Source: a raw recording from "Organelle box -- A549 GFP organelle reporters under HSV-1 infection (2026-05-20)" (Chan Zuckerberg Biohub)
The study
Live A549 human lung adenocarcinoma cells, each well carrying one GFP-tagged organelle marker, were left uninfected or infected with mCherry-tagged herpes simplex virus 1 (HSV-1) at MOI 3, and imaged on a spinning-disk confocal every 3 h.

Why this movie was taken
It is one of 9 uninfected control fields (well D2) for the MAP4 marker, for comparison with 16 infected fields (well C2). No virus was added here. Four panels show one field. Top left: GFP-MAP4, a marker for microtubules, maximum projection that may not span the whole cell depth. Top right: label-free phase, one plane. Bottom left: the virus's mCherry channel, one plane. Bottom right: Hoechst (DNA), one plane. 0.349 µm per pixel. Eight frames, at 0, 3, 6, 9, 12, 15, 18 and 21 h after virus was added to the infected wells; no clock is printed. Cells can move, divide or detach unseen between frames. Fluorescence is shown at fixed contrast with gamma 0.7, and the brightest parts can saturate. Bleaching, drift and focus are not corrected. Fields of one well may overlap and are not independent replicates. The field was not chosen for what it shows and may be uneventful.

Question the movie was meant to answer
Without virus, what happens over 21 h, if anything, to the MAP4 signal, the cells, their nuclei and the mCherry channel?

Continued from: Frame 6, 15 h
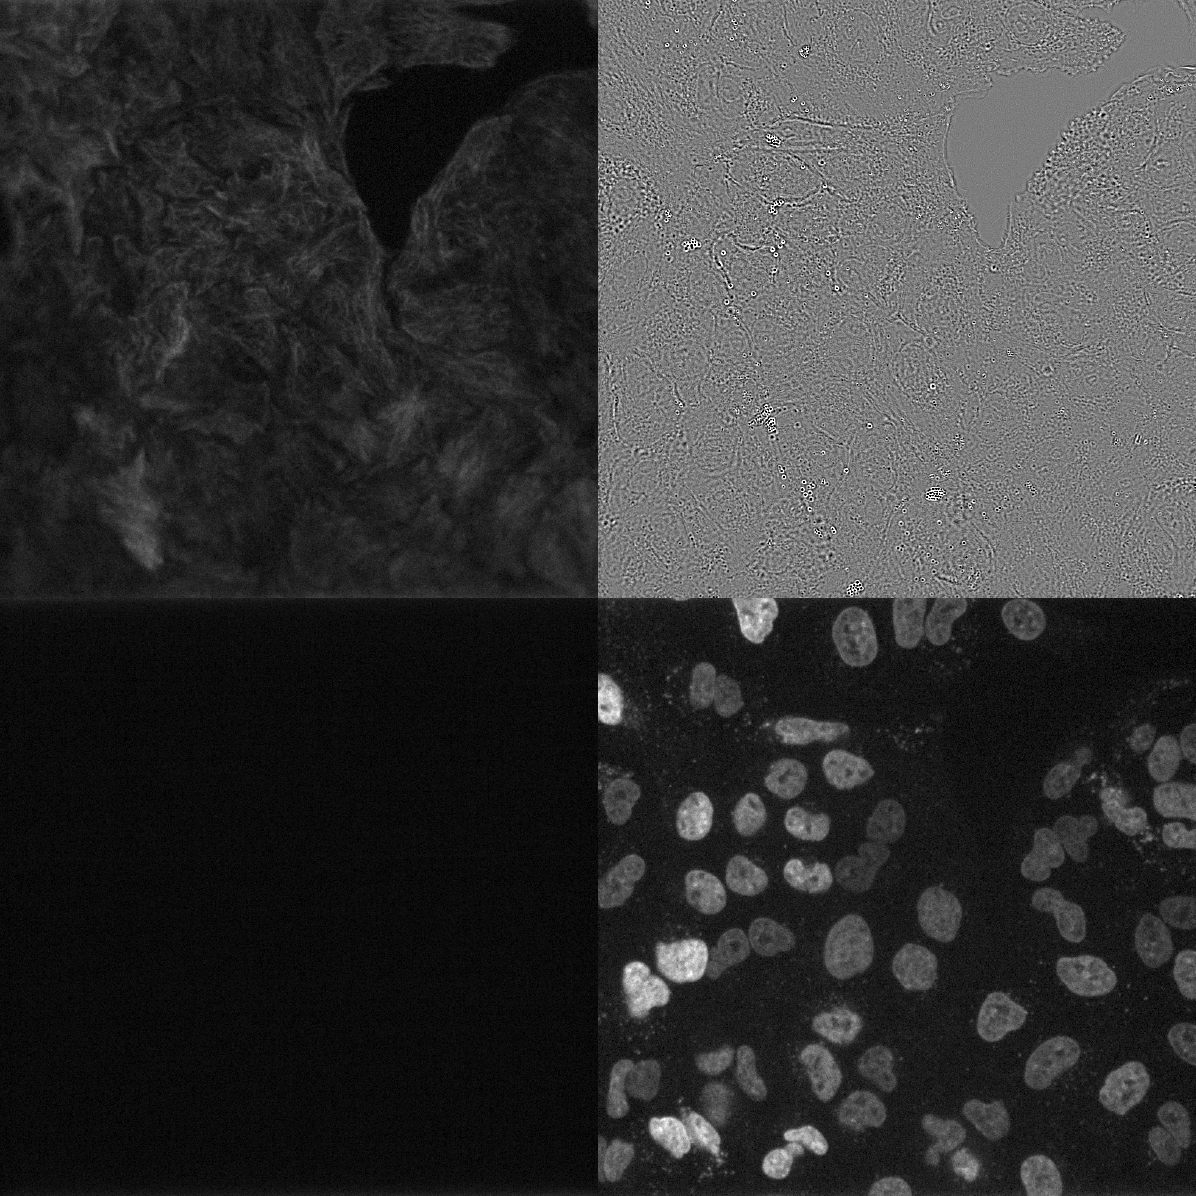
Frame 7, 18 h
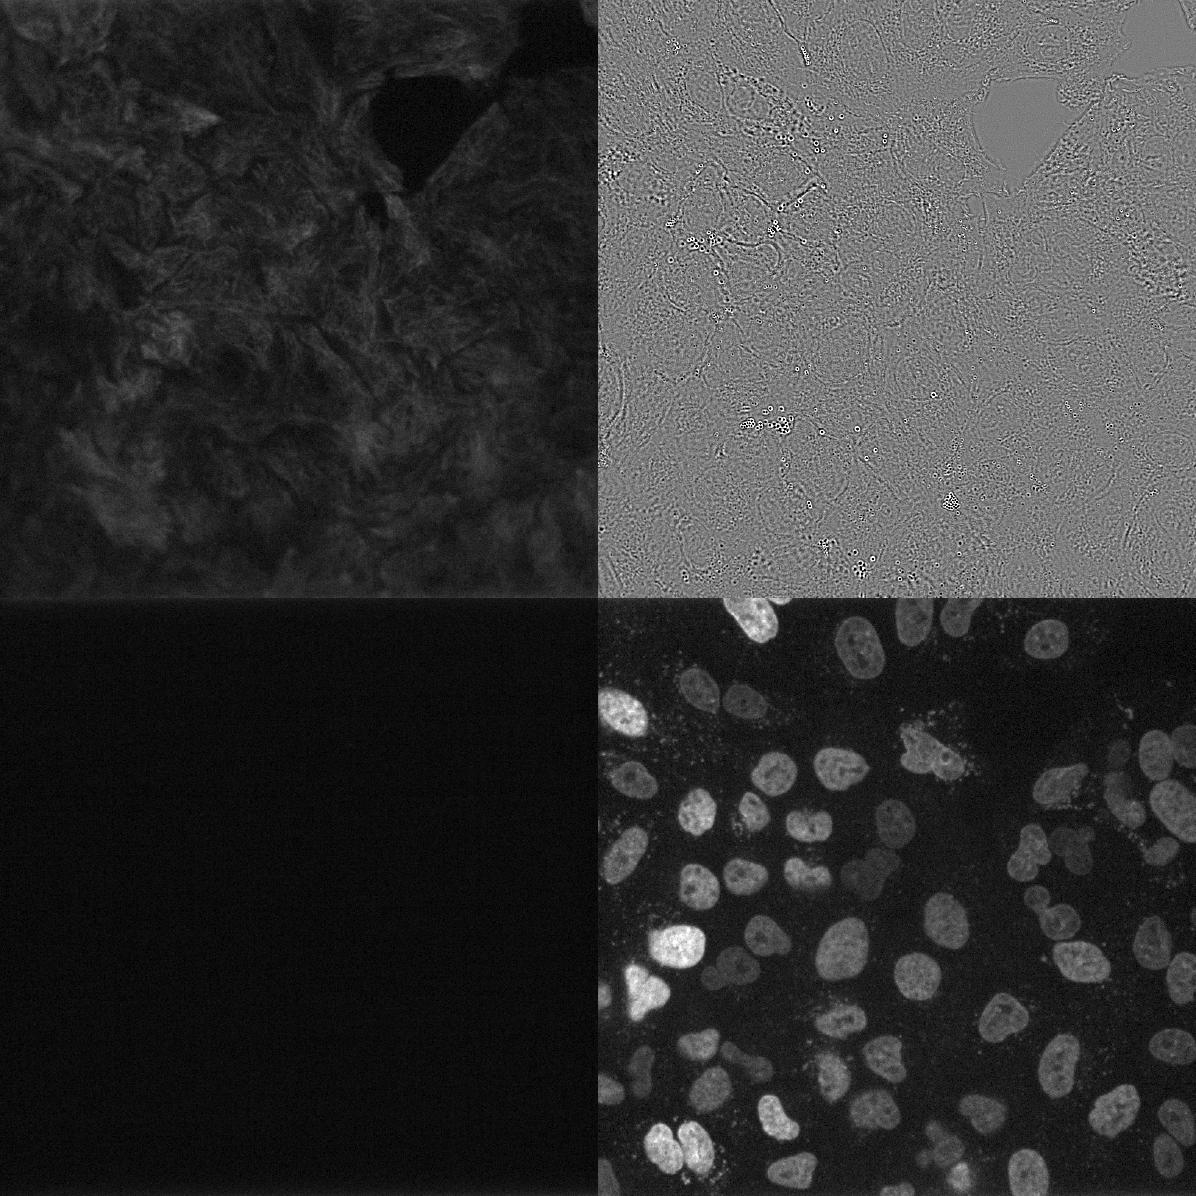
The sheet is now closing its main gap by spreading, with little visible division. The cells above and to the right of the opening have met across its upper neck, cutting it off from the open substrate beyond and leaving a smaller hole lined by MAP4-positive margins. At the new junction, phase shows contact where MAP4 is barely above background, as expected if a thin lamella arrives before many microtubules. An elongated nucleus of the upper sheet has moved about 45 µm toward this edge, accompanied by the DNA-positive specks that lay ahead of it at 15 h, and is again irregular. It was already multilobed at 0–9 h, before it neared the gap, so migration probably stretched it for a time but did not create its lobes.

No nucleus is condensed and no new daughter pair is clear, so most cells are in interphase. Two frames without a condensed figure could reflect sparse sampling of a brief event, or early slowing by crowding. The daughters near the lower edge have moved apart, and the DNA body between them is no longer visible; those at left have enlarged. A bilobed nucleus on the right has a narrower neck but uncondensed chromatin, favouring interphase lobulation over division.

MAP4 remains dim and soft, but fibrous in places, so network loss is not supported. mCherry stays at background.

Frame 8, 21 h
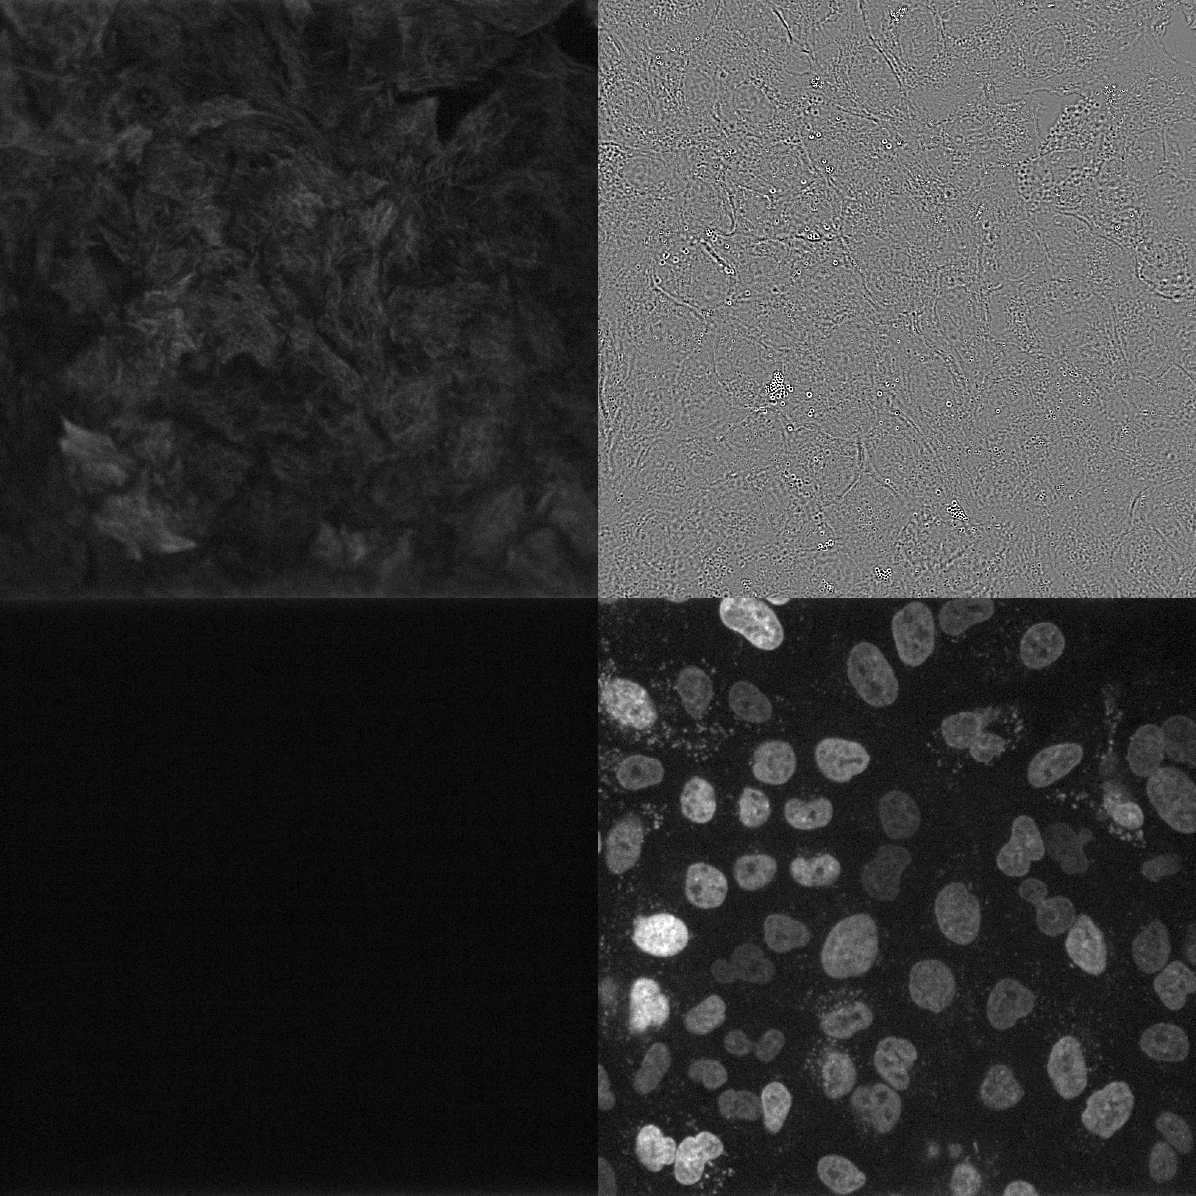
The sheet has almost sealed its last enclosed hole, and the cells are still dividing. The multilobed nucleus beside the opening has moved on into former hole territory, its lobes now splayed around a deep cleft. Its cell probably crawled in; the lobes match those it had at 0–9 h, so stable malformation is likelier than breakdown. MAP4 fibres run through the newly covered area, consistent with spreading cells carrying their microtubules with them.

At lower left, a single round nucleus is replaced by two smaller ones, each holding about half its DNA signal. Its bright MAP4-positive cell, already angular with pointed margins, has become two such cells. These are probably daughters respreading after an unseen mitosis, which argues against division having stopped at 18 h. Nearby, a dumbbell nucleus now appears as two bodies; lobe separation or a focus shift could explain this. A right-hand nucleus is brighter and more irregular, its fate unclear.

MAP4 is no brighter or sharper overall than at 15–18 h, but fibres are still visible centrally and the cells stay spread. Without virus, a fibrous network therefore persists through growth and gap closure. This movie does not settle whether the lasting dimness reflects projection depth, bleaching or cell crowding. mCherry stays at background throughout.

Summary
A549 cells use an interphase microtubule array for shape and transport, then rebuild it as a spindle at division. GFP-MAP4 reports the polymer it binds, plus unbound protein. The cells kept cycling. Two rounded cells at 0 h had probably each become two daughters by 3 h, and two interphase nuclei were replaced by pairs in the same interval. At 6 h, two metaphase plates, two separating chromatin pairs and one nucleus probably in prophase were present together; by 9 h the plates and pairs had given way to decondensed nuclei. Another plate at 12 h, and a second rounded cell at the left margin, became nuclear pairs by 15 h. Nuclei in the field rose from about 40 to about 70, although migration may contribute. Daughters respread and rebuilt fibrous MAP4 arrays, seen at 9 and 12 h. Division and spreading cut open substrate from about 27% of the field to about 1%: the lower gaps were largely covered by 15 h, the main opening was cut off at 18 h and nearly sealed at 21 h. Spindles were never resolved, only haze in rounded cells.

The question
This movie answers partly. Without virus, cells divide, spread towards confluence and keep mostly interphase nuclei; no death is certain, though the lower-edge clump and one irregular right-hand nucleus are unresolved. The mCherry channel stays at background in all eight frames, which is clear. Fibrous MAP4 is plain at 6 and 12 h and persists, dimmer, at 21 h, so no lasting network loss is visible. MAP4 intensity is unreliable. The 3 h fall is focus: nuclei and phase blur together and all recover at 6 h. The softening from 15 h does not recover by 21 h although nuclei stay sharp; projection depth, bleaching or crowding could contribute. Other uninfected fields of this well dim at different times, which argues against one timed loss of microtubules. Infected fields should therefore be compared by fibre organisation within well-focused frames. One field cannot show how far controls vary.

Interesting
Lobed nuclei entered mitosis by 6 h, and a 12 h plate with a trailing strand still gave two nuclei. Unstable nuclear shape may not block division; I am fairly confident for division, less for accurate segregation, because another pair at 15 h had a DNA body between its nuclei. H2B imaging every few minutes plus chromosome counting would test it.

One nucleus, multilobed from 0 h, travelled roughly 100 µm into the closing gap, appearing elongated at 12–15 h and lobed again at 18–21 h. Its lobes preceded the gap, so migration may stretch the nucleus reversibly rather than malform it; I am fairly confident of identity, less of the mechanics. Faster tracking with lamin and a rupture reporter would separate deformation from breakdown.

Small Hoechst-positive puncta surround several interphase nuclei and become more numerous by 21 h, here and in three other uninfected fields. They could be micronuclei, dye in lysosomes, mitochondrial DNA, engulfed debris or mycoplasma. I am confident they exist, not what they are. Lysosomal and mitochondrial markers, cGAS staining and mycoplasma PCR, with dye-free and fixed controls, would discriminate.

